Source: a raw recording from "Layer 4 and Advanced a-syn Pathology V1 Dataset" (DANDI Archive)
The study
Alpha-synuclein preformed fibrils, which seed Lewy-like aggregates, were injected into mouse primary visual cortex (V1), and neuronal calcium was imaged there in living mice months later. Scnn1a-Cre:GCaMP8s mice were used for layer 4, 3-6 months after injection; Thy1-jRGECO1a mice for a later stage.

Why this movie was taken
It is one of many recordings, a spontaneous activity run 6 months after injection. The file does not say whether this mouse got fibrils or was a control. Two-photon imaging shows GCaMP8s, targeted mainly to layer 4 excitatory neurons; it brightens when they fire and does not label aggregates. Left: fluorescence, fixed contrast. Right: the same field as dF/F against each pixel's 30th percentile in this clip, 0% (black) to +57% (white), extra smoothing, dim pixels damped; fine speckle is noise, embossed edges are tissue motion. The clip is 59.6 s from a longer run (raw frames 1105-1704 of 3000, 10 per s); each of 150 frames averages 4 raw frames (0.4 s), so fast events are blurred. Frames are rigidly aligned (largest shift 1 px); bleaching is uncorrected. Scale not recorded; no stimulus times are given.

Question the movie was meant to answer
What spontaneous calcium activity, if any, occurs in this V1 field, where and when, and is any of it shared between cells?

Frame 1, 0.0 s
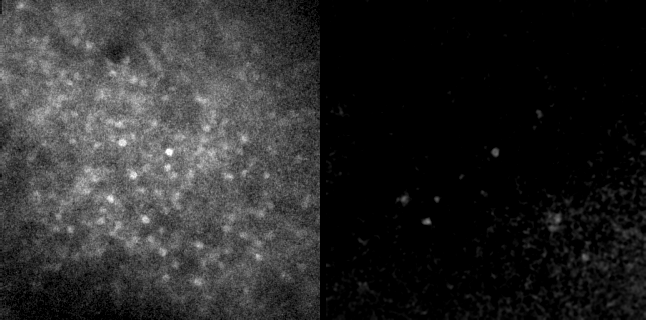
This is a patch of living visual cortex in which GCaMP8s reports calcium mainly in layer 4 excitatory neurons, the cells that receive much of V1's thalamic input and pass it on within the local circuit. When one of them fires, voltage-gated channels admit calcium, the sensor brightens within milliseconds (half-rise under 5 ms in mouse V1; PMC10060165), and the signal fades as calcium is pumped out and buffered. Dozens of small somata sit in a haze of labelled dendrites and axons plus out-of-focus cells; the dark gap near the upper edge is probably a blood vessel. With no stimulus times given, the recording asks which cells fire spontaneously and whether they do so together. Alpha-synuclein aggregates could alter this, but they are unlabelled and this mouse's treatment is unknown.

The network is now mostly quiet, with sparse, modest activity. One soma near the centre stands clearly above its own baseline, and a few scattered cells below it are weakly raised. Several equally conspicuous somata show no dF/F rise, so their brightness probably reflects sensor level or resting calcium rather than current firing. Dim tissue toward the lower far corner carries a weak, grainy rise, probably part diffuse signal and part photon noise. A single frame cannot show whether the raised cells are starting or finishing their transients, or are coupled.

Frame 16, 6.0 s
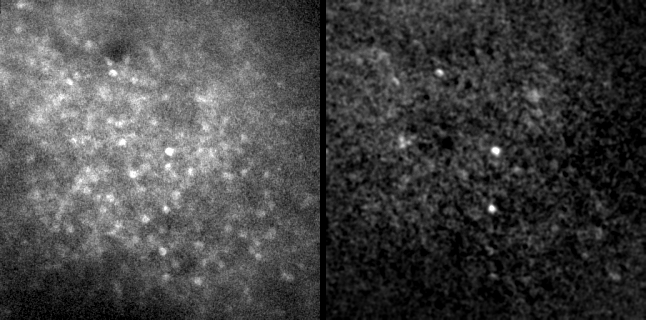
The field moves from near silence to a shared rise in activity, with a few neurons firing strongly on top. The central soma had nearly returned to baseline by 0.8 s, so its first signal was the tail of an earlier transient. A faint field-wide flash passes at 1.2 s, and by 2.0 s almost nothing is raised. At 4.0 s a faint diffuse rise appears on the vessel side of the field, then spreads across most of it by 6.0 s, when mean brightness is about 10% above baseline. This probably reflects many axons and dendrites active together, driven by common thalamic or cortical input or a change in arousal; a change in overall brightness unrelated to calcium could contribute.

Within this rise the central neuron begins to brighten at 4.0 s and fires strongly by 4.4 s, as a cell beside the vessel brightens more slowly; another below the centre has joined by 6.0 s. The conspicuous soma left of centre does not join, so recruitment is selective.

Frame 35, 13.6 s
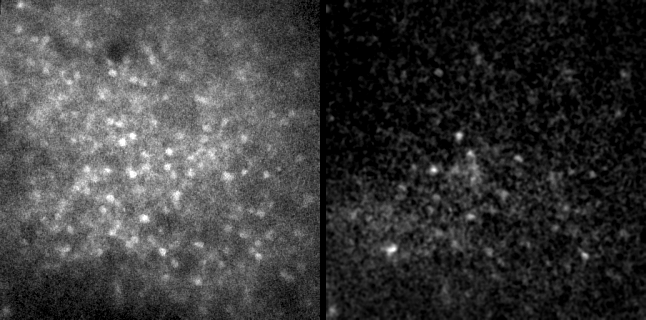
The population event reaches its peak recruitment, then breaks into pulses as different neurons take over. From 7.2 to 9.6 s roughly ten somata are raised at various times during the diffuse rise. The central neuron stays strongly elevated until about 10.4 s, and the vessel-side cell is brightest from about 8 to 10.4 s. GCaMP8s usually decays within about a second after a few spikes, so these plateaus probably reflect repeated firing. Peaks are staggered, suggesting shared drive that each cell follows differently. The conspicuous soma left of centre stays silent while its immediate neighbour fires, reinforcing that recruitment is selective.

The diffuse signal is strongest at 10.0 s, about 17% above baseline. It falls almost to baseline at 11.2 s, returns at 11.6-12.0 s, drops at 12.4 s and rebounds to about 13% at 12.8 s before waning. Common input probably comes and goes in short bouts. The neighbour, nearly quiet at 11.2 s, and a cell below and left of it fire again with the 11.6-12.0 s return and stay bright through the 12.4 s gap, so their firing outlasts the pulse. A local patch of probable neuropil below centre persists. By 13.6 s both cells begin to dim as a lower-left cell brightens amid a weak diffuse rise in the lower field.

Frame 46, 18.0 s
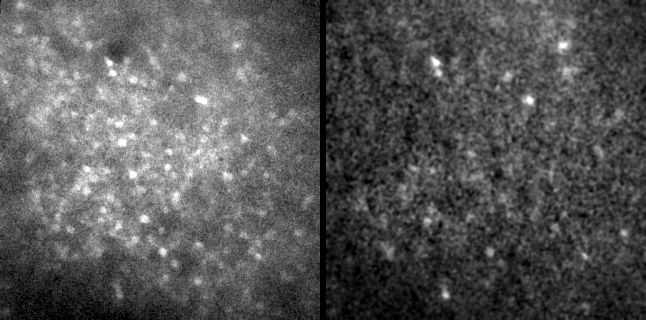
The network falls almost silent, then enters a second diffuse rise with a different set of strongly firing cells. The earlier active neurons fade despite a brief field-wide rise of about 9% at 14.4 s, and by 15.2 s little is raised. The diffuse signal returns from 15.6 s and covers the field by 16.0 s, about 14% above baseline, before most somata light up. A change this fast and widespread fits shared input reaching many fine processes.

Strong firing then appears in sequence. A cell near the lower edge, already faintly raised at 15.2 s, is clearly active by 16.4 s. A cell against the vessel and another between it and the far side of the field fire by 17.2 s, and a cell nearer the upper corner joins by 18.0 s. These cells far outshine nearby tissue, as expected of individual spiking neurons. No soma near the centre fires strongly this time, so similar diffuse events probably recruit different subsets.

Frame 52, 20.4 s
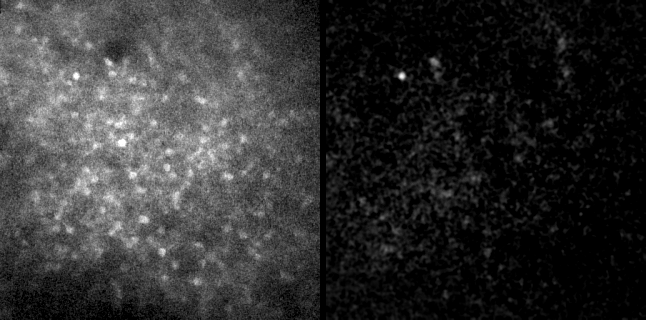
The second population event runs for about another 1.6 s, then ends abruptly as the shared drive probably withdraws, leaving one neuron strongly active. While the diffuse signal persists to 19.6 s, firing passes unevenly among cells. The neuron between the vessel and the far side fades steadily, and the lower-edge cell is almost silent by 19.6 s. A neighbour of the upper-corner cell brightens at 18.8 s, and a cell just right of centre peaks modestly at 19.6 s. The vessel-side neuron stays bright and strengthens again at 19.2-19.6 s, which suggests renewed spiking, since a single GCaMP8s transient would only decay.

The diffuse signal then falls at 20.0 s, lingering through the centre and left, and is nearly gone by 20.4 s. The vessel-side neuron dims with it. Another neuron, on the left side of the vessel, does the opposite: faintly raised at 19.6 s, it is strongly active at 20.0-20.4 s. Its opposite timing shows that individual firing is not simply a scaled copy of the shared signal.

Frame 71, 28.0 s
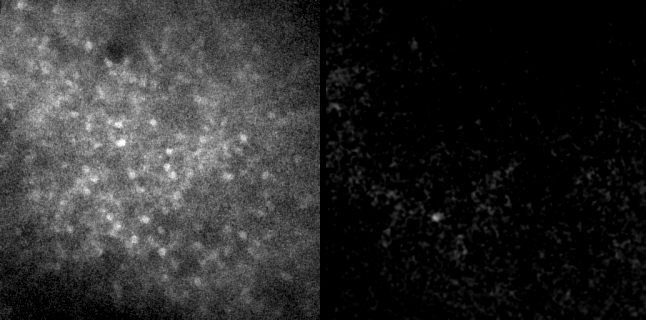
The network settles into sparse, asynchronous firing, with weaker diffuse rises that recruit few neurons. The neuron left of the vessel holds its strong signal to 21.2 s as a diffuse rise of about 8% passes, then drops to a lower plateau and is almost silent by 25.6 s. Its firing probably tapers off, since this is slow for a single GCaMP8s transient. A cell on the far side of the field is raised from about 21 to 24 s, strongest at 22.4 s.

A second diffuse rise at 24.8-25.2 s brings in two cells right of centre, and the conspicuous soma left of centre brightens at 25.2 s, beside a short streak that may be its proximal dendrite. It is therefore probably a functional neuron with a high baseline, not one permanently silent. It stays raised at 25.6 s after the diffuse signal has fallen.

The strongest rise here, about 10% at 26.4 s, favours the vessel's own side, yet comes without a burst of strong somatic firing. By 28.0 s diffuse signal survives only faintly at the left and in the lower field, where one lower-left cell is active. The tissue pattern departs slightly from the clip average from 27.2 s, so a small focus shift may contribute to these late, faint patches.

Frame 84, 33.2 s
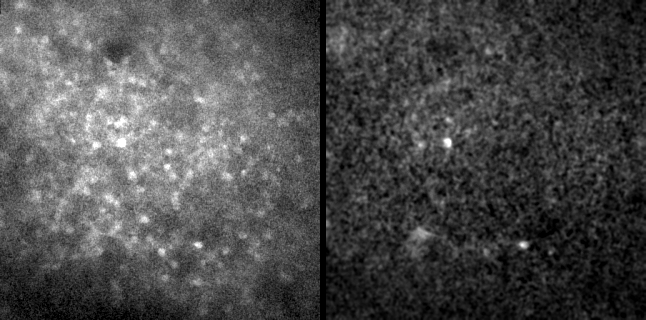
The network drops almost to silence, then enters a third field-wide rise, this time with the conspicuous soma left of centre among its strongest members. The weak activity of 28.0 s thins out until, at 30.4 s, one lower-field neuron is nearly the only cell raised. It had brightened by 29.6 s and stays up while field brightness is about 10% below baseline, so it can fire without any shared signal.

Diffuse signal covers the field at 31.2-31.6 s, with that neuron and a neighbour raised, then retreats toward the vessel side by 32.4 s as both fade. It is back by 32.8 s and stronger at 33.2 s. The lower neuron brightens again, suggesting renewed spiking. The conspicuous soma, no brighter than its surroundings at 32.8 s, jumps to the top of the display range at 33.2 s as a cell beside it lights up. It was silent in the first event, so its recruitment probably varies between events.

The pattern of inactive somata changes little as the field brightens, so axial motion is not needed to explain the rise, though a small shift cannot be excluded. A broad lower-left patch at 33.2 s is probably local processes or out-of-focus cells.

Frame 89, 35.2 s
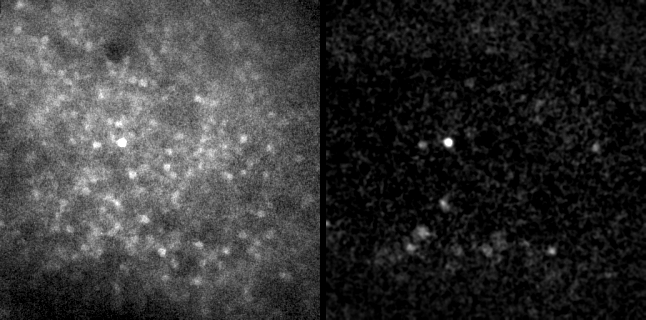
The third event comes in two pulses, and one neuron fires through both. The diffuse signal falls by more than half at 33.6 s, returns first on the vessel side at 34.0 s, peaks across the field at 34.8 s, about 18% above baseline, and is nearly gone at 35.2 s. The conspicuous soma left of centre dips only slightly at 33.6 s, then sits at the top of the display range from 34.0 s and stays there after the fall, so its signal probably reflects sustained spiking.

Other cells take turns. The lower neuron fades by 34.4 s, just as a far-side cell flares briefly. The conspicuous soma's left neighbour and a lower-right cell peak at 34.8 s. A cell below the conspicuous soma, active from 34.0 s, and a lower-left pair outlast the pulse. That pair emerges where the broad patch lay at 33.2 s, so the patch probably included real firing.

Between 34.8 and 35.2 s the field loses about 13% of its brightness, roughly half its height above the clip's dimmest moments. That is not too fast for this sensor, whose half-decay was near 0.2 s in fly neurons (PMC10060165), so an abrupt withdrawal of shared input remains plausible.

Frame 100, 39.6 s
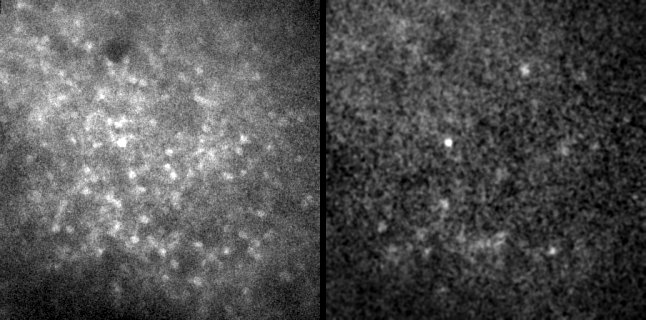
The network keeps alternating between brief diffuse rises and near silence, while few neurons fire strongly. The diffuse signal is raised at 35.6-36.0, 37.6 and 39.2-39.6 s, extending the two-pulse pattern of the third event at roughly 1.6-2 s spacing. This could be slow rhythmic input. At 36.8 s the whole field sits about 8% below baseline, so active somata also look dim, although the conspicuous soma left of centre still stands far above its surroundings. The cell-body pattern hardly changes across these swings, which gives little support to motion as their cause; a shared brightness change unrelated to calcium remains possible.

The conspicuous soma stays active throughout. Its dimming at 36.8 s largely follows the field, but at 37.6 s it is truly weaker despite the diffuse rise, then brightens strongly at 38.0 s as that rise wanes. This opposite timing suggests renewed spiking, probably in successive bursts.

Other cells participate briefly: one between it and the vessel flares at 36.0 s, and its left neighbour fades after 37.6 s. The lower-left pair weakens, while a far-side neuron near the upper edge lights up by 39.6 s. No large group of strongly firing cells joins these pulses.

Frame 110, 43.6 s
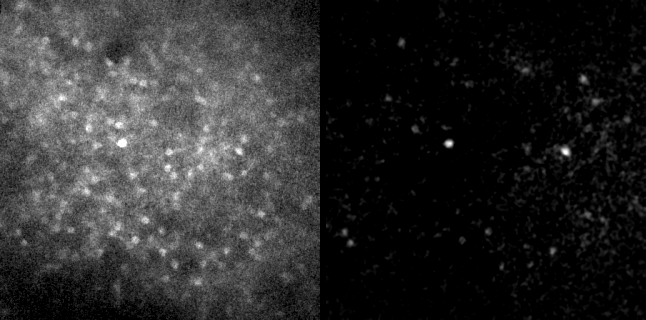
The rise that began near 39.2 s grows into a fourth population event, lasting about 4 s and recruiting roughly ten neurons in turn. This duration breaks the earlier 1.6-2 s spacing and weakens the case for a regular rhythm. The diffuse signal is strongest around 40.8 s, about 21% above baseline and the clip's highest so far, yet most cells light up afterward. Shared drive probably brings neurons to threshold at different times, perhaps helped by local recurrent excitation.

A lower-right neuron is strongest from 40.0 to 41.2 s and fades as a far-side cell fires strongly from 41.2-41.6 s. The far-side cell near the upper edge sags, then brightens again, suggesting a second burst. By 42.0-42.8 s, cells beside the vessel and a pair near the lower-left edge join.

The diffuse signal falls from 17% at 42.8 s to just below baseline at 43.6 s, surviving only faintly on the far side, and most somata dim together. Withdrawn input is the likely cause. The conspicuous soma left of centre, active throughout, and the far-side cell remain bright, probably reflecting continued or very recent spiking.

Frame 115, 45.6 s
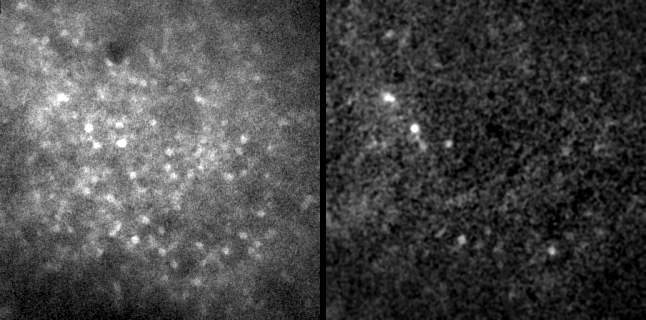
The network falls nearly silent, then enters a fifth diffuse rise that recruits a compact group of neurons on the left. By 44.4 s almost only the conspicuous soma left of centre and the far-side cell remain raised, both at about 30% dF/F. Part of their fade follows a field that has sunk about 10% below baseline; the rest fits firing that has stopped or slowed while calcium is cleared. Neither brightens with its surroundings as diffuse signal returns at 44.8 s, so shared input does not simply restart the cells it drove last.

By 45.2 s, two neurons to the left of the conspicuous soma light up, and by 45.6 s a weaker cell beside the nearer one joins. Both had also risen moderately together near 42.8 s, late in the fourth event. Around the farther one, a local haze precedes the compact somatic signal, probably from nearby active processes or out-of-focus cells. This clustering could reflect local shared input or mutual excitation, but two events cannot establish coupling. A lower-field neuron, raised since 44.8 s, and the lower-right neuron of the fourth event, raised again at 45.6 s, show that recruitment also reaches distant cells.

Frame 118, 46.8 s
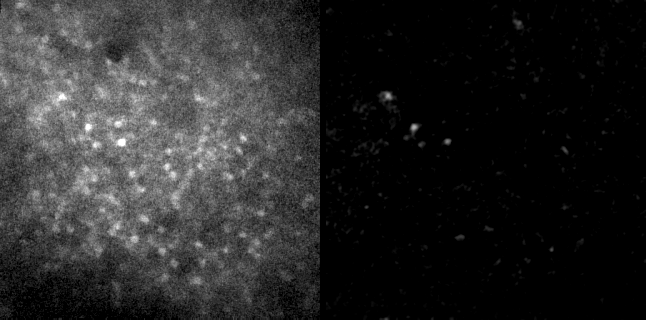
The fifth population event peaks and ends within about a second, leaving the left-side group as its most active survivors. Diffuse signal is strongest at 46.0 s, about 13% above baseline, especially around the farther left neuron, where a patch of haze probably reflects local axons and dendrites; by 46.8 s it has almost vanished. Both left neurons stay strongly raised through 46.4 s, and both still stand about a third above baseline at 46.8 s while their surroundings lie below it. Their shared onset and similar duration fit common drive to the group, without requiring a direct connection between them.

The lower-field and lower-right neurons fade before the collapse, probably because their firing has already stopped. The conspicuous soma brightens modestly with the diffuse signal to 46.0 s and then falls, suggesting at most a few new spikes, while a cell near the upper edge beyond the vessel brightens weakly.

Between 46.4 and 46.8 s the whole field loses about 14% of its brightness. The pattern of cell bodies holds steady, so this looks more like withdrawn input, or a shared drop in brightness, than tissue moving out of focus.

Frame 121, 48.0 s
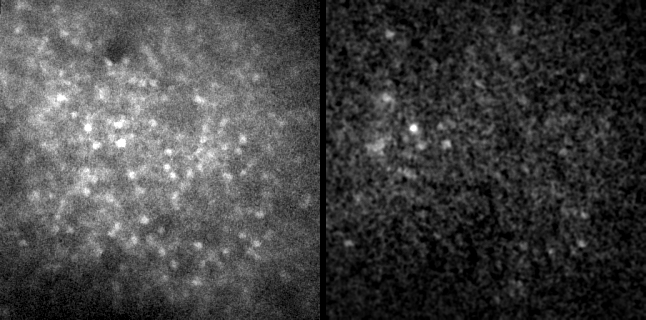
The network falls briefly to near silence, then enters a sixth diffuse rise that re-engages the left side. At 47.2 s the nearer left neuron remains the clearest survivor, with the farther one and the conspicuous soma only faintly raised, probably because calcium is clearing after their firing slowed. Here the two left neurons first part company. Diffuse signal returns by 47.6 s, favouring the left and vessel side, and reaches most of the field by 48.0 s.

The nearer left neuron brightens with it and is the strongest cell by 48.0 s, rising well above its surroundings, which suggests renewed spiking. Shared input can therefore probably restart a recently active cell, unlike the fading cells at 44.8 s. The farther neuron and conspicuous soma gain little beyond the background. A hazy patch below the farther neuron grows steadily, probably from local processes or out-of-focus cells.

A cell against the vessel brightens only at 47.6 s, while one near the upper-left corner persists. So the same diffuse rise reaches neighbouring cells unequally.

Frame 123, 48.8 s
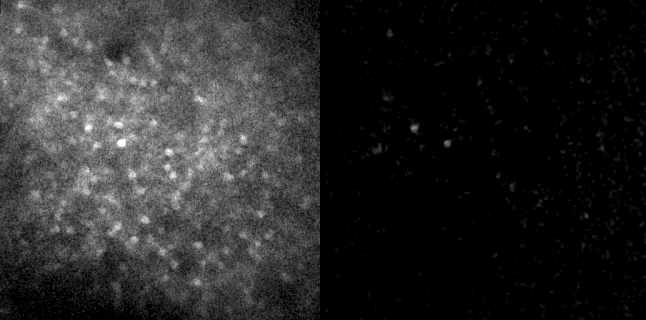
The sixth diffuse rise ends about as quickly as the fifth, and the network returns to near silence with only a few left-side neurons above baseline. The shared signal is already falling at 48.4 s and is almost gone by 48.8 s, surviving as faint speckle mainly toward the far side. Inactive somata keep their contrast against nearby tissue as the field dims, so the loss looks like withdrawn shared input or a general brightness drop rather than a change of focus.

The nearer left neuron dims steadily from its 48.0 s peak, as expected if its renewed burst was brief and calcium is now clearing. The farther neuron and the hazy patch below it fade too. The conspicuous soma instead holds nearly steady at 48.4 s while the background falls, and so stands out more, then dims less than its neighbour, suggesting a few late spikes. A cell to the right of the vessel is briefly and weakly raised at 48.4 s. This event therefore recruited few strongly firing cells, fewer than the fourth.

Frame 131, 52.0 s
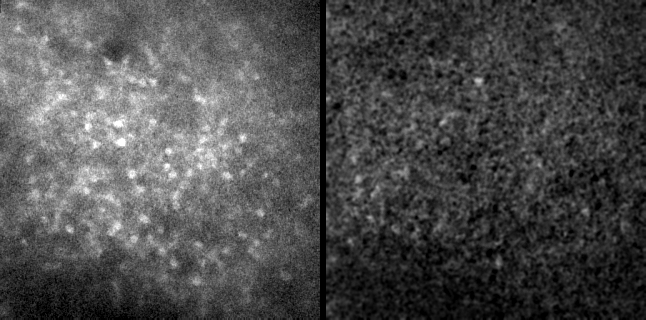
The network passes about two quiet seconds, broken by one weak pulse, then enters a seventh diffuse rise that recruits few strongly firing cells. Weak diffuse signal favours the left at 49.2 s, spreads over the whole field at 49.6 s at only about 5% above baseline, and shrinks to the far and lower side at 50.0 s. The nearer left neuron keeps fading apart from a small rise with that pulse, while a neighbour just above it and a lower-left cell are weakly raised at 50.0 s. The conspicuous soma gains slightly at 49.2-49.6 s, then declines, which suggests at most a few spikes before clearance.

Diffuse signal covers the field by 50.8 s and strengthens to about 13% at 52.0 s. By then one neuron below and to the right of the vessel has brightened above it, along with a few weaker lower-left cells. Weak shared input could raise calcium in fine processes without driving most somata to fire. A broad rise with so few active somata could also include a brightness change unrelated to calcium. Inactive cell bodies keep their places and relative contrast, so tissue motion is a weaker explanation.

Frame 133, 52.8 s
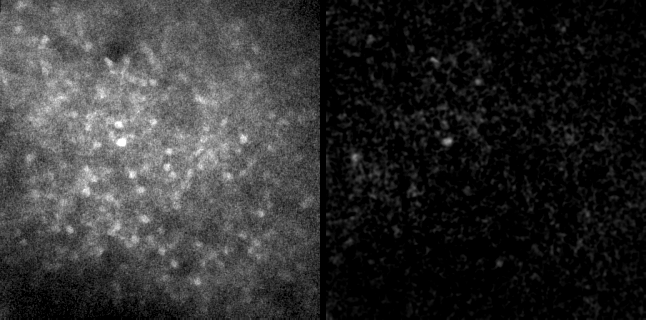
The seventh diffuse rise ends within about 0.8 s, and the conspicuous soma left of centre fires as it collapses. Diffuse signal recedes first from the lower field at 52.4 s, then almost everywhere by 52.8 s, leaving a faint trace on the left. Shared input is probably withdrawing, since inactive somata keep their contrast as the field dims.

The conspicuous soma stood barely above its surroundings at 52.0 s, yet by 52.4 s it reaches about 40% dF/F, matching the neuron below and right of the vessel, and it still holds 30% at 52.8 s. A local rise against a falling background suggests new spiking. It also brightened during falling diffuse signal at 38.0 s and held steady through the fall at 48.4 s, so late firing may recur in this cell, perhaps through delayed local excitation.

The neuron below and right of the vessel remains bright at 52.4 s, then fades, and a lower-right cell is also raised at 52.4 s. A left-edge cell strengthens by 52.8 s, and a short streak beside the vessel, probably a process, persists.

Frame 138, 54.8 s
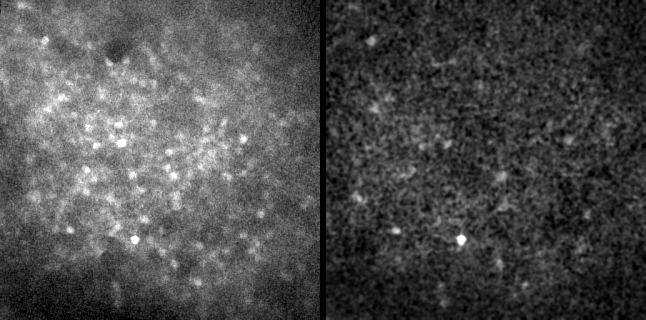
The network enters an eighth diffuse rise, which builds on the left before reaching the far side, while two lower neurons fire in succession. Weak diffuse signal favours the left and lower field at 53.2 s and stays largely on the left through 54.0 s, while the far side falls almost silent. It then covers nearly the whole field by 54.4-54.8 s. This could be activity recruited across the cortex. The pattern of cell bodies does not change as the signal spreads, so a tilt of the tissue through focus is less likely, though not excluded.

The somatic firing is clearer. A lower-left neuron appears at 53.2 s, peaks at 53.6 s and stays raised to 54.8 s, consistent with a burst that tapers as calcium clears. A second neuron to its right, the lower-field cell that joined the fifth event, is only slightly raised at 54.0 s, fires strongly by 54.4 s and reaches the top of the display range by 54.8 s, probably through continued spiking. Haze around it at 54.4 s, probably local processes, fades as its soma strengthens. The conspicuous soma, still raised from its late burst at 53.6 s, dips at 54.4 s and recovers only modestly, so it is not a strong participant here.

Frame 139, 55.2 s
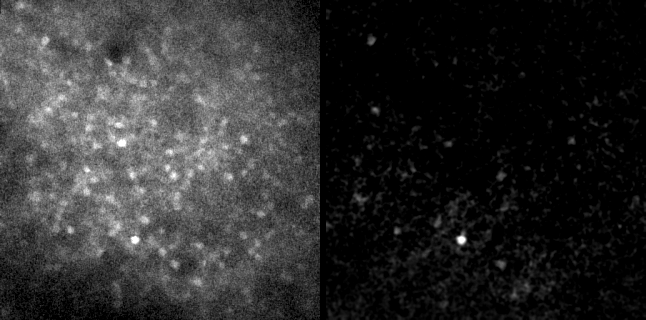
The eighth diffuse rise collapses within 0.4 s, while the second lower neuron keeps its strong calcium signal. The shared signal disappears from almost all of the vessel side and centre but survives faintly in the lower field, whereas the seventh event receded from the lower field first. The order of withdrawal therefore varies between events, which could mean that input ends at different times across the patch. The field loses about 13% of its brightness, a fall the sensor can follow in 0.4 s, and inactive somata keep their contrast against nearby tissue, so withdrawn input or a shared brightness drop explains this better than motion.

The lower neuron stays at the top of the display range as its surroundings go dark, which points to continued or very recent spiking largely independent of the diffuse signal. The first lower-left neuron has lost about half its signal but is still some 20% above baseline, so its calcium is still clearing. The conspicuous soma is barely raised, so it does not repeat the late firing seen at 52.4 s, and such firing is not a fixed sequel to each collapse.

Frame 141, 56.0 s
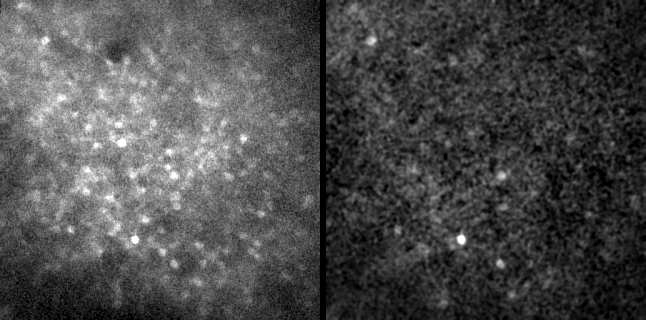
The cortex enters a ninth diffuse rise within about 0.8 s of the last collapse, while the second lower neuron keeps its calcium high. The diffuse signal is stronger on the left at 55.6 s and covers nearly the whole field by 56.0 s. This repeats the eighth event's left-to-far-side order, which could mean activity reaches the left first. Inactive somata neither shift nor lose contrast beyond noise as it rises, so there is little sign of tissue tilt.

The lower neuron has now been strongly raised since 54.4 s, too long for a few spikes under GCaMP8s, so it has probably fired repeatedly through both the collapse and this new rise. Three cells already faintly raised at 55.2 s brighten modestly: one near the upper-left corner, one just right of centre and one in the lower field. The lower-right cell that was raised at 52.4 s stands out again at 55.6 s. The conspicuous soma does not join strongly, so recruitment remains selective.

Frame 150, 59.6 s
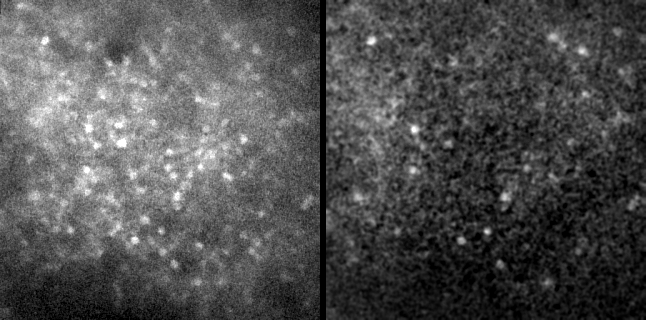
The ninth diffuse rise proves one of the clip's longest, staying about 12-17% above baseline from 56.0 s to the end while the lower neuron's long bout slowly winds down. That neuron sits at the top of the display range through 57.6 s, then dims steadily but is still about 36% above baseline at 59.6 s, so its calcium has been high for over 5 s, probably because firing tapers rather than stops. The first lower-left neuron flares again at 56.4-56.8 s and fades.

Diffuse signal covers much of the field at 57.2-57.6 s, with a local haze right of centre. A cell just below centre fires there by 58.0 s and stays bright, with a short streak that may be its process. By 59.2-59.6 s the diffuse signal favours the upper and left field while the lower far side is dimmer, which could be local input. The nearer left neuron of the fifth and sixth events fires at 59.6 s, the upper-left corner cell brightens again, and a far-side pair near the upper edge is active. The conspicuous soma is moderately raised.

The clip thus ends with selective, staggered firing, only loosely tied to a shared signal; it cannot show an effect of alpha-synuclein.

